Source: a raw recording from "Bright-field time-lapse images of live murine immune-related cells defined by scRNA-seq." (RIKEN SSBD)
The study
The depositors filmed single live mouse cells, then isolated them with an automated cell picker and assigned each cell's type by single-cell RNA sequencing. One set covers three cell lines (T cell, leukemia, hematopoietic progenitor); the other covers primary CD4+ T, CD8+ T and B cells from blood.

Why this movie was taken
It is one of many recordings in a collection pairing live-cell appearance with sequencing-defined type, and was not chosen for any event. The cell was typed as the leukemia line; the three lines were imaged as a mixture (inferred from the file name). No treatment, stimulus or control is recorded; medium, temperature and substrate are unknown. Greyscale bright field, Nikon Ti2-E, 20x, one focal plane; there is no marker, and brightness is optical contrast that depends on focus. 30 frames, 1 min apart, 0 to 29 min, none dropped or averaged. The field is 32 x 32 µm, enlarged 4x to 0.08 µm per pixel, so fine detail is limited. The crop appears re-centred on the cell in each frame (inferred), so travel cannot be measured and neighbours or debris may seem to shift. Any other cell in view is of unknown type.

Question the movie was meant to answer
What do the outline, surface and internal texture of this cell look like over 29 min, and do they, or its relation to anything beside it, change?

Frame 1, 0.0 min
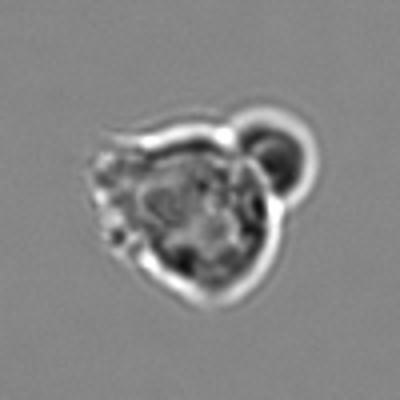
The subject is a single mouse leukemia-line cell, a blood-derived cell that normally grows in suspension or loosely attached. Its shape is set by an actomyosin cortex beneath the plasma membrane. Where actin polymerises against the membrane, the cell extends thin ruffles; where membrane peels off the cortex, or the cortex breaks, cytoplasmic pressure inflates a rounded bleb. With no stimulus recorded, the movie follows this spontaneous shape behaviour for 29 min, before sequencing assigned the cell's identity.

The cell is already polarised, about 15 µm across. One side is ragged and knobbly with poor edge contrast, which suggests thin, folded membrane such as ruffles or short protrusions, while the remaining margin is smooth and refractile, as expected where the body is thick and rounded. Inside, the cytoplasm is granular, and a paler region with curved contours is probably the nucleus, possibly indented, though its border is uncertain without a marker.

On the flank roughly opposite the ragged side sits a smooth dome 5–6 µm wide, nearly free of granules. This is where a polarised leukocyte carries its uropod, the contractile rear knob; some leukaemic cells polarise this way spontaneously (PMC7010256), and other cells of this line in the collection keep a similar smooth rear opposite their ruffles. A thin curved line separates the dome from the granular cytoplasm, so a large bleb with cortex at its base, or an attached small cell or apoptotic body, would look similar. Prompt retraction would favour a bleb, persistence opposite the protrusive side a uropod, and movement independent of the cell a separate body.

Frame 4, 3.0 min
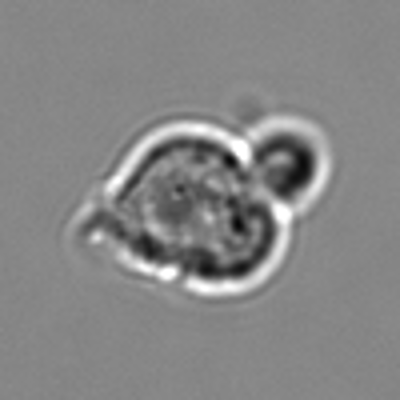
The cell is rebuilding its protrusive side from minute to minute while the dome persists. The broad ragged margin is withdrawn within the first minute, and a blunt, granular protrusion about 4–5 µm wide pushes out from the neighbouring flank. By 2 min that flank carries only a faint, low-contrast fringe, probably thin or out-of-focus membrane, and by 3 min the cell has a tapered protrusion on its original ragged side. Such turnover suggests that local actin assembly and contraction compete, with no site winning for long. Granules rearrange as the body changes shape, so the cytoplasm is still being deformed and mixed.

Since the dome keeps its place and its roughly 6 µm size, the shifting protrusions are not simply the whole cell turning. In other cells, typical blebs retract within a minute or two, so a short-lived bleb is now less likely. An attached body or a stable, uropod-like rear fits better. The dividing line has become a paler neck, but focus could alter this, so continuity of cytoplasm is unproven.

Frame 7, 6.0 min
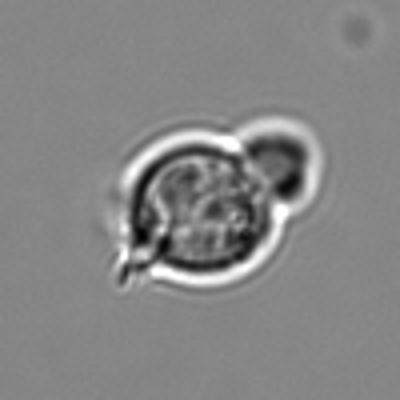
The cell is pulling its protrusive side in and rounding up. By 4 min the taper has lengthened into a finger about 4–5 µm long. It narrows to a pointed spike at 5 min, and only a short, frayed stub remains by 6 min, while the body goes from elongated to nearly circular, about 12 µm across. Cortical actomyosin tension is probably drawing the thin membrane back into the body. The stub sits farther round the margin than the spike did while the dome stays in place, so it either swept sideways or formed at a new site.

The narrow taper could also be drawn out by a small adhesion, but whether this side leads or trails cannot be read from shape alone. An out-of-focus particle slips about 10 µm past the cell between 3 and 6 min, along the axis from body to dome. In a view re-centred on the cell, that is what crawling away from the dome would look like, with the dome as the rear, though the particle could be drifting by itself. The dome is still granule-poor and keeps a broad base; its flatter, more even look may be a focus change. Inside, a curved pale contour now faces the stub, possibly the nuclear edge or a membrane fold.

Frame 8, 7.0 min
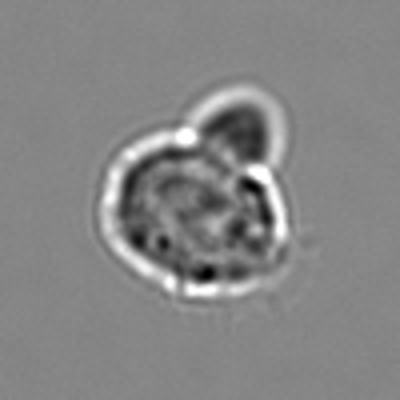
The cell has absorbed its frayed stub and started thin protrusions on another flank. Only a small notch in the margin may mark where the stub was, while a faint fringe with fine, filament-like extensions now lies about a quarter-turn round the body from the dome. The dome has itself shifted some 30° around the field, so the cell probably rolled or pivoted. That turn cannot explain the fringe, which has also moved relative to the dome, so actin has probably begun pushing membrane out at a new site.

The body has changed from nearly circular to broader and angular, so the rounding was brief. The dome, still granule-poor, has changed from a round cap to a lopsided, blunt cone on a base of similar width, about 6–7 µm. It is therefore deformable, which weakens the idea of an unchanging sphere, though a soft attached body could also be squeezed or tilted. The interior looks blurrier, so focus may account for the altered nuclear contours and the dark spots near the margin.

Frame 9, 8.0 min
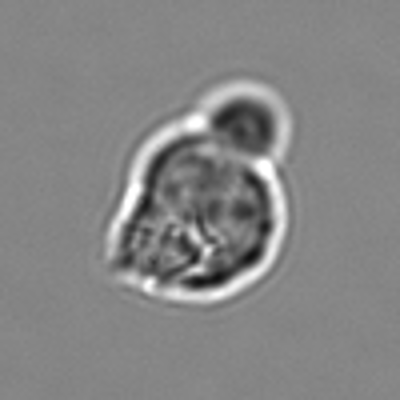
The cell has dropped the fringe and pushed a broad protrusion out on a different flank, almost opposite the dome. The fringed margin is now smooth and refractile, while a blunt, granular wedge extends from a rounded body. Because the dome has hardly moved, an in-plane turn cannot explain the switch; actin-driven extension, helped by flow of cytoplasm, is more likely. Fine granules now crowd the wedge, and a sharp, branched line separates it from the smoother body. That line could be a surface fold, where membrane gathers as the cell changes shape, or the nuclear edge; sharper focus there may exaggerate it.

The dome has rounded up from its lopsided cone into a cap on a base still about 6 µm wide, so its deformation was temporary, as expected of a soft body under surface tension. The front-and-rear arrangement has returned with the dome again at the rear, which supports the uropod idea, but an attached body remains possible.

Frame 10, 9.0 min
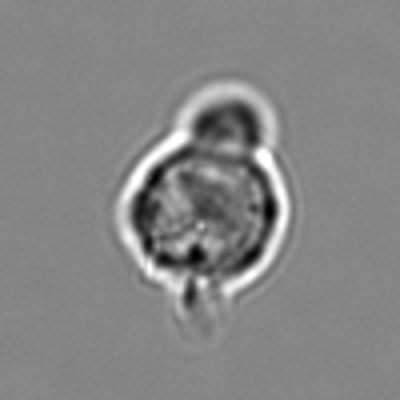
The cell has drawn its granular wedge back into the body and put out a much thinner protrusion nearby. The main body is almost round again, about 12 µm across, and a faint lobe 4–5 µm wide and long now projects nearly opposite the dome. The protrusive site has moved some 50° around the margin while the dome moved far less, so whole-cell turning does not explain it. The lobe's low contrast and few granules suggest a thin, actin-driven sheet, though a bleb lying out of focus could look similar; the dark streak at its root may be a fold or material caught in the neck.

The sharp branched line has gone along with the wedge, which favours a surface fold over the nuclear edge, unless focus shifted. The dome keeps its roughly 6 µm base, but the body's dark contour now continues beneath it. Cortex persisting across a constricted neck would give this line, and so would a separate body in contact. Other cells in the collection show such a line beneath bulges that they later absorb, so it does not settle what the dome is.

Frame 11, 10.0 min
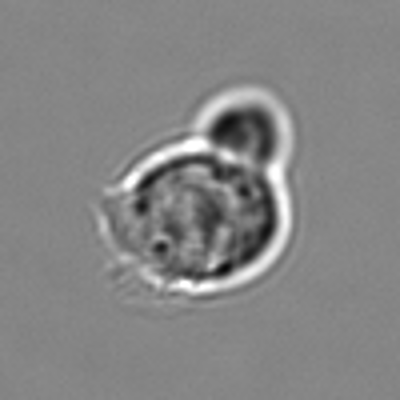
The cell has withdrawn its thin lobe and is spreading a broader front about a quarter-turn round the margin. The body has stretched from nearly round to egg-shaped, about 14 µm long, and ends in a pale, blunt wedge roughly 5 µm wide. The dome shifted only 10–15° the same way, so turning in the image plane accounts for little of the move. A fringe of fine extensions lies between the old and new sites. The protrusive zone may therefore have swept along the cortex, with the fringe being new ruffles or retraction fibres left behind.

Two compact dark spots, about 1 µm across, now sit near the wedge's base, and a third lies near the dome. They may be vesicles or dense granules, but a focus change could also have revealed them.

The dome is rounder, and a bright cleft cuts partway across its base. This suggests a tightening neck or a separate body in contact; the rest of the junction remains unresolved.

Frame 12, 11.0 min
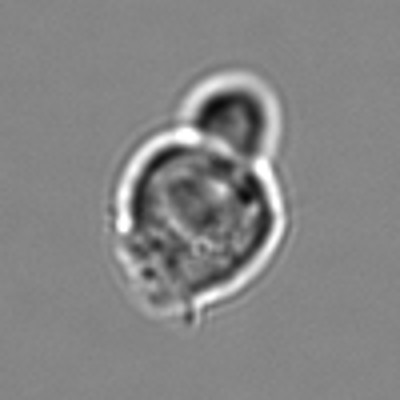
The cell has retracted its pale wedge and refilled a broad, granular front about 50° round the margin, roughly opposite the dome. The wedge's old flank is now smooth and refractile, while the new front is about 8 µm across its base. Since the dome turned only about 10° the same way, the cortex itself has changed. The front occupies the region that was fringed at 10 min, so that fringe was more likely early protrusion than retraction fibres left behind. A short spike at one edge could be a ruffle or a tether.

Several dark spots now crowd the front, probably vesicles or granules carried in by cytoplasmic flow. A pale arc behind them bounds a smoother oval, perhaps the nuclear edge holding granules back. The dark spot near the dome has persisted, so it is probably a real structure.

The dome stays granule-poor and directly behind the new front, where a uropod would lie. The pale line along its base is longer but still incomplete, so the neck may be narrowing, though contact with a separate body would look much the same.

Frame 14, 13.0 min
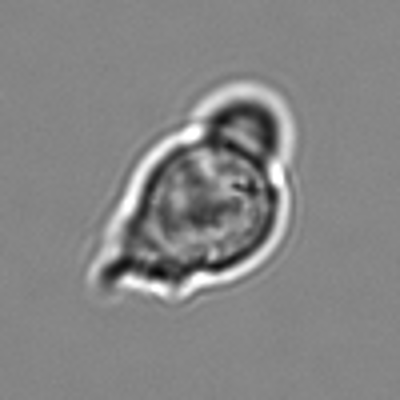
The cell narrows its broad front, then recasts it as a scalloped protrusion. By 12 min the front has contracted to a pale cone, giving the cell a teardrop shape. A minute later, the protrusive side has swung about 50° back round the margin and carries a finger roughly 2 µm wide and a smaller corner, with an inward-curving edge between them. The dome turned only about 10° in all, so the front itself is being remodelled. An edge pulled in between two points suggests cortical tension acting between small adhesions, though two separate ruffles could look the same.

The dark spots at the front are gone by 12 min, drawn back into the body or lost from focus. A pale contour still bounds the rounded interior behind the protrusion, modestly supporting a nuclear edge.

The dome is lower and broader, and paired dark and pale lines now cross nearly its whole base. Cortex drawn tight across the neck of a bulge would give such lines, and so would two apposed cells, so the dome's identity stays open.

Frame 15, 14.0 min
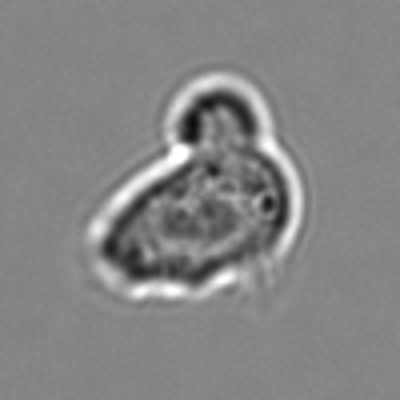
The cell is filling its two-pointed protrusion into a broad, blunt front while sprouting fine extensions on a separate flank. The finger has merged into a front about 5 µm across, and the scalloped edge has partly filled in. This suggests cytoplasm or new actin is advancing between the points, so any adhesions pinning that edge were weak or short-lived. The body has stretched from round to oblong. A faint fringe now marks the formerly smooth margin; at 10–11 min a similar fringe preceded a front, but these could also be retraction fibres.

The paired lines across the dome's base have largely gone, and similar grey texture runs from dome into body through a neck still 5–6 µm wide. This favours continuous cytoplasm, as in a uropod-like bulge whose neck can tighten and relax, although a focus change could hide a boundary. No distinct granule has entered the dome. A compact dark spot near its base and another near the flank are probably vesicles or granules.

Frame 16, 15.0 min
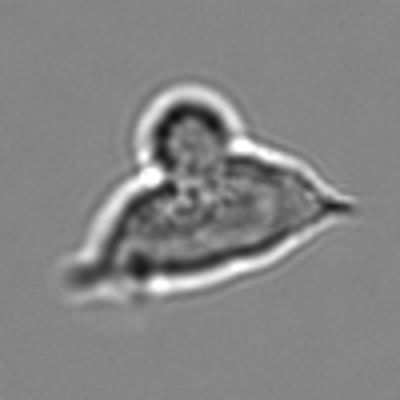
The cell is stretching along one axis, drawn out at two nearly opposite ends. It lengthens from about 16 to 23 µm tip to tip, while the body beneath the dome thins and the scalloped margin becomes smooth and gently curved. One end, previously rounded, tapers to a sharp spike. The other has narrowed from a blunt front to a low-contrast finger with a faint skirt, probably thin membrane. Tension between two adhesions would produce this spindle, although opposing actin-driven protrusions could too. After allowing for the dome's roughly 25° turn, the spike lies close to the 14 min fringe, so that fringe may have marked an attachment or an early protrusion.

The dome remains about 6 µm wide despite the stretch. Fine mottled texture now crosses its neck and enters its base, strengthening the case for continuous cytoplasm, though overlap with a separate body could look similar. The flank's dark spot is no longer visible, so it moved or left focus.

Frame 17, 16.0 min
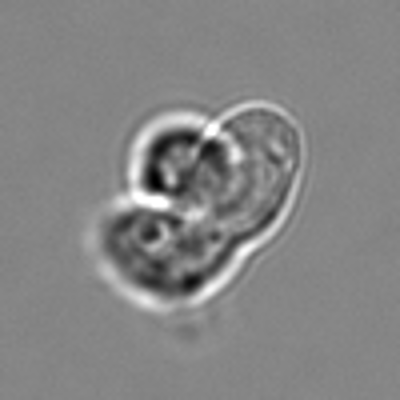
The cell has lost its spindle shape and swollen into two broad lobes, one on either side of the dome. The long axis has turned about 25°, and allowing for that, the sharp spike's end has become a smooth, rounded lobe about 7–8 µm wide. Its thin, even outline and sparse granules suggest a large bleb, inflated by cytoplasmic pressure where the cortex weakened, perhaps after an adhesion let go. A smooth, actin-driven sheet remains possible, and prompt retraction would favour the bleb. The opposite lobe is granular, and its finger is gone apart from a faint patch outside the margin. A shallow waist between the lobes may mark a contracting cortical band.

The dome's outline now appears to continue as a pale arc inside the new lobe, so the two overlap at different heights. A uropod raised off the substrate would overlap a lobe spreading beside it, as would a separate body, and a nuclear edge or focus change could mimic the arc. The overlap therefore leaves the 14–15 min continuity standing. In the granular lobe, a dark, pale-rimmed spot is probably a vesicle or vacuole.

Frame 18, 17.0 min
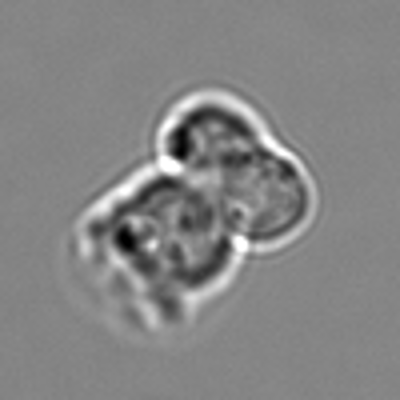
The cell is re-establishing a front and a rear: it spreads a thin margin from its granular lobe while partly drawing in the smooth one. A faint, streaked fan about 10–12 µm wide now fringes the granular end, probably a lamellipodium whose streaks are ruffles. The faint patch there at 16 min may have been its beginning or surviving membrane.

On the other side of the waist, the smooth lobe has shortened from roughly 8 to 5 µm and gained a thicker, more refractile edge, while its junction with the granular body has sharpened into a notch. Cortex re-forming and contracting after a bleb would produce this, although a retracting sheet remains possible.

The dome has swung back 30–40°, reversing the previous turn, and the smooth lobe swung with it. The dome has broadened to about 7 µm, the cleft between it and the lobe has opened into a shallow saddle, and the pale internal arc is gone. The two now look like neighbouring swellings of one rear, joined by continuous cytoplasm, though focus could still hide a boundary.

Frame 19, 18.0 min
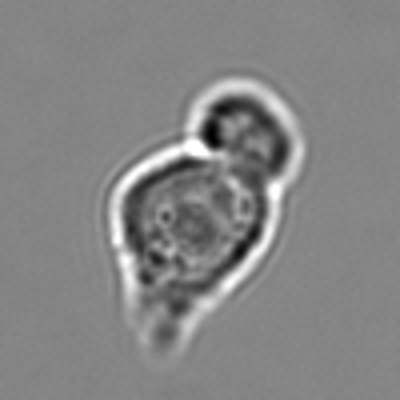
The cell has absorbed its smooth lobe and become a single rounded body with a narrow protrusion at one end and an enlarged dome at the other. The lobe's outline and its notch with the granular body are gone, leaving an egg-shaped body about 12 µm wide. This loss within two minutes of the lobe's appearance supports a bleb drawn in by re-formed, contracting cortex. Alternatively, the lobe may have held part of the smooth nucleus, which has now moved back. A smooth oval about 6–7 µm across, bordered by pale-rimmed granules or vesicles, is probably the nucleus, now central and in better focus.

At the opposite end from the dome, the streaked fan has collapsed into a low-contrast cone about 4–5 µm long, with dark granules at its base. Tension is probably gathering the thin margin, though a new protrusion is possible.

As the lobe vanished, the dome stayed swollen at about 7 µm, up from 5–6 µm before 14 min, and grey texture crosses its neck on the lobe's former side. Some of the lobe may have drained into it. A dome that fills as its neighbour empties is better explained as part of this cell, a uropod-like rear, than as a separate body, although a tilt or focus change could exaggerate the swelling.

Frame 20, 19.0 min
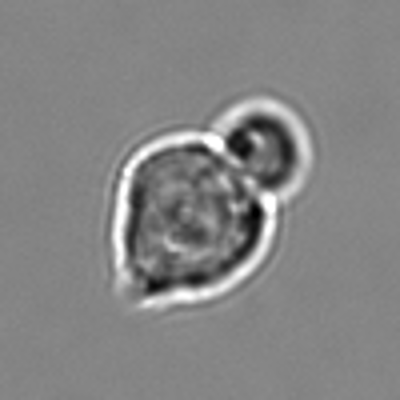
The cell has hauled in its cone and become compact again, about 12–13 µm across. Only a blunt corner with a faint, frayed tip remains, so the cone was more likely gathered-up membrane being retracted than a new protrusion, as expected from cortical contraction. The corner lies about 25–30° round from the cone's tip while the dome turned only about 15°, so the retraction was uneven as well as partly rotational. The dark granules at the cone's base are no longer distinct, and a pale arc now crosses the interior, probably part of the nuclear edge or a fold seen at a different focus.

The dome has shrunk within a minute from about 7 to under 6 µm and become rounder, while a pale line now spans most of its base, broken near the middle. The neck is probably tightening and squeezing cytoplasm back into the body, as contractile cortex at a uropod would do. A separate body would have little reason to change size so fast, though its apparent size could shift with tilt or focus. A compact dark patch inside the dome, beside the neck, may be an inclusion or edge shadow.

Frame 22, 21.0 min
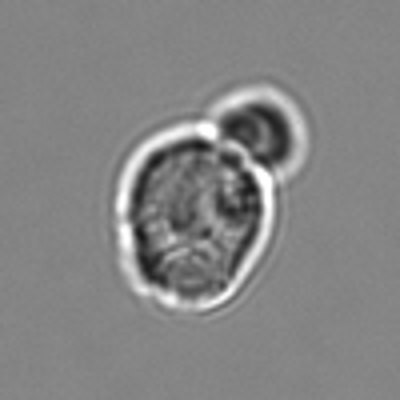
The cell briefly re-extends its frayed corner, then replaces it with a smooth, rounded end. At 20 min the corner lengthens into a point with a faint fringe, so the retraction seen at 19 min was only a pause. A minute later the point is gone, and a lobe about 6–7 µm wide occupies a site some 40° round the margin, while the dome turned only about 15°. The lobe's even, refractile outline and smooth interior suggest a bleb inflated by cytoplasmic pressure. Curved pale lines at its base could be old cortex or folds left by the withdrawn membrane, though a nuclear edge is possible. Dark, pale-rimmed spots clustered on the flank near the dome are probably vesicles.

The body's margin now runs almost unbroken beneath the dome and bows slightly into it. After the open neck at 18 min, this looks like cortex closing across the base of a uropod-like bulge; a separate soft body pressed against the cell would give the same outline. The dome's dark patch has become a ringed centre, then a diffuse shadow, so focus may explain it better than a fixed inclusion.

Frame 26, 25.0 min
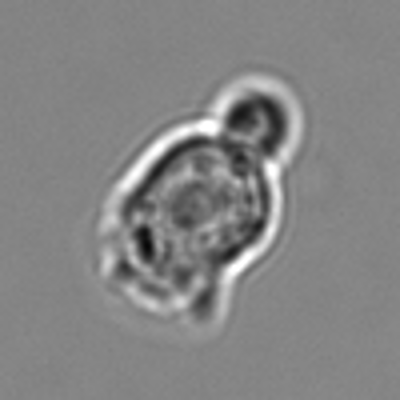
The cell reuses one flank, turning a brief finger into a broad, ruffled front opposite the dome. A low-contrast finger about 5–6 µm long appears beside the smooth lobe at 22 min and shrinks to a frayed notch a minute later. A pale, textured protrusion then grows from that side, and by 25 min the front is about 10 µm wide, with two projecting corners and a faint skirt. Residual actin machinery or a small adhesion may have kept this site primed. The front's new dark, pale-rimmed spot may be a vacuole, perhaps formed by closing ruffles, or a fold.

The 21 min lobe lost its basal lines at 22 min and merged into an oval body by 23 min, as a retracting bleb would. A central oval is probably the nucleus, in clearer focus.

The dome's neck stays about 6 µm wide throughout, with the dome directly behind the active side, as a uropod would be. From 23 min a dark granule lies close to the neck, reaching its mouth at 24 min without visibly entering. A cortical barrier at the neck would hold it back, and so would the boundary of a separate body.

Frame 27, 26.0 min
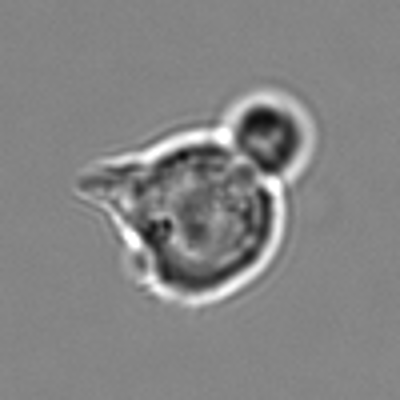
The cell has collapsed its broad front and drawn a single tapered protrusion out of another flank. The old ruffled margin is now smooth, rounded and refractile, as expected where cortical contraction pulls membrane back, while a pointed cone about 5 µm long projects roughly 40–50° round from the front's nearer corner. The dome turned only about 10° the same way, so the protrusive site itself has shifted. A small knob on the margin between the two sites is probably a remnant of the front. The cone could be new actin-driven extension or the nearer corner, swept round and drawn out by an adhesion.

The front's large dark spot has become a smaller cluster deeper in the body. It may be a vacuole carried inward and broken up, though a crumpled fold fits as well.

The dome is now almost circular, its dark rim closed beneath it and a pale line spanning its base, with the neighbouring granule, now paler, still outside. A tightly constricted neck would give a uropod this outline, and a separate body in contact would too; a focus change may also sharpen the boundary.

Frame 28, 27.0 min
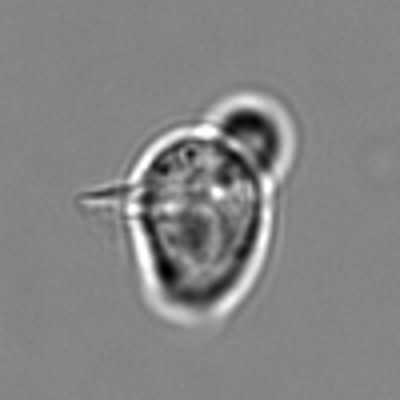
The cell has drawn most of its cone into the body, leaving a thin spike, and has lengthened along another axis. The spike keeps the cone's site and nearly its 4–5 µm reach but is only about 1 µm wide. This fits membrane retracting around a small adhesion as a fibre, although a thin sheet seen edge-on could look similar; a faint skirt beside it may be residual membrane. The marginal knob is gone, and the body has become a smooth egg with a blunt end roughly opposite the dome, so cytoplasm was probably pushed there as the flank contracted.

A pale contour around a darker oval lies toward that end, probably the nuclear edge, while dark vesicles or granules crowd the half nearer the dome. The flank's earlier dark cluster is no longer identifiable.

The body's margin now runs unbroken beneath the dome and bows into it, leaving a cap. The dome therefore sits partly above or below the rounded body and is seen through it. A uropod lifted off the substrate would overlap in this way, as would a separate body, so the unbroken line does not show that cytoplasm is cut off.

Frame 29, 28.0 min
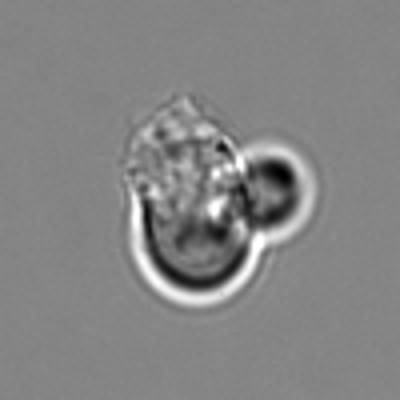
The cell has reopened a broad, ruffled front where only a spike remained, giving it a clear front and a smooth rear. The dome has swung about 45–50° round the body, and allowing for that turn, the front is centred close to the spike's site. Probably the cell rolled or pivoted while actin spread membrane from a flank kept active, perhaps by a small adhesion. The front is about 9 µm across, low in contrast and knobbly with a pointed tip, as expected of thin, folded membrane. The opposite margin is a smooth, refractile arc, consistent with rounded cortex under tension.

Mottled granules fill the front half, while the smooth half opposite may hold the nucleus, though the earlier pale oval is no longer traceable.

The dome now projects as most of a circle, about 5–6 µm wide. It lies on the flank, roughly a quarter-turn from the front rather than opposite it, so the front and a dome-marked rear are out of line here. Its base is a patchy dark line instead of the unbroken margin seen at 27 min, as tilting of an overlapping knob would produce, though a separate body or a focus change could do the same.

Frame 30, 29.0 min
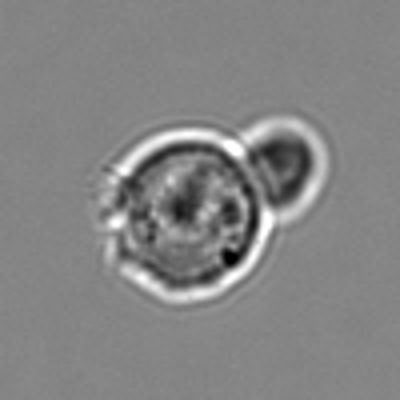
The cell has pulled its broad front back in and rounded up to about 12 µm across, so that front lasted only about a minute. Smooth, refractile margin now covers most of it, as expected when cortical actomyosin contracts faster than actin pushes outward. A frayed patch roughly 4 µm wide remains nearly opposite the dome. After allowing for the dome's turn of about 15–20°, it matches the front's far edge and is probably leftover ruffles or retraction fibres. The slightly faceted margin beside it could be slack membrane. With only this patch still protrusive, the cell again has its active side facing away from the dome.

Granules ring a darker central area, perhaps the nucleus, though its border is unclear. The compact dark spot near the margin is probably a vesicle or dense granule.

The dome is now flattened against the body, whose margin again runs unbroken beneath it, with a second pale line just inside the dome. Persisting for 29 min makes it no ordinary bleb. Its swelling and open neck at 14–18 min and its usual place behind the active side fit a uropod-like rear closed off by cortex at the neck. An attached soft body remains possible, and nothing here identifies one.

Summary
This leukemia-line cell remodelled its surface throughout but kept a loose front-to-rear axis, with protrusions forming mostly on the side facing away from a persistent dome. Probably actin assembly pushed out ruffled fronts, while cortical actomyosin tension pulled them back; neither was labelled. A ragged margin at 0 min was withdrawn within a minute, and later protrusions usually lasted only 1–3 min. The body alternated between compact (about 12 µm at 6, 9, 19 and 29 min) and elongated, reaching 23 µm as a two-ended spindle at 15 min, perhaps stretched between adhesions. Smooth lobes at 16 and 21 min were absorbed within about two minutes, as expected of blebs inflated by pressure and drawn in by re-formed cortex, although displacement of the nucleus is possible. Broad fronts formed at 25 and 28 min and collapsed within a minute. Granules and vesicle-like spots rearranged as the body deformed. A granule-poor dome, usually 5–6 µm wide, stayed attached from start to finish; it swelled to about 7 µm at 17–18 min, as the first lobe was absorbed, and shrank back by 19 min.

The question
The movie answers clearly for outline and surface, but only partly for texture and the dome. Outline and surface changed repeatedly: ragged and polarised (0 min), round with a thin lobe (9 min), spindle-shaped (15 min), egg-shaped with a smooth end (21 min) and round with a frayed patch (29 min). The interior stayed granular, but one focal plane and no marker leave nuclear edges, vesicles and folds uncertain. The dome never detached. Its junction looked open at 14–15 and 17–18 min but closed at 13, 26, 27 and 29 min. A uropod-like rear of this cell, with a neck that tightens and relaxes, is favoured; an attached soft body remains possible.

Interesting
1. The dome outlasted every other bulge. Leukocytes and leukaemic cells carry a uropod at the rear (PMC7010256), and two other cells of this line in the collection keep a smooth, granule-poor rear opposite their ruffles. A progenitor-line cell on the same plate absorbs a dome with an equally closed-looking base. Confidence is high for persistence and moderate for a uropod-like rear; a small cell or apoptotic body is not excluded. Membrane and DNA dyes in z-stacks, uropod markers such as CD44 or moesin, and photobleaching of a cytoplasmic dye across the neck would settle it.

2. The main protrusion lay at least 120° from the dome in about 25 of 30 frames, with exceptions at 7, 15, 16, 27 and 28 min. A contractile rear would confine protrusion in this way, although contact with a second body could also bias it. Out-of-focus particles slipped past toward the dome's side at 2–6 and 24–27 min, as if the re-centred cell were crawling away from it, but they may have drifted. Confidence is moderate for the axis and low for travel. Uncropped tracks, or inhibiting ROCK to weaken the rear, would test this.

3. One flank reactivated repeatedly, from finger to front at 22–25 min and from spike to front at 27–28 min. Residual actin machinery or a small adhesion may prime it. Confidence is moderate for reuse and low for mechanism. Actin and adhesion reporters, or non-adhesive substrate, could distinguish them.

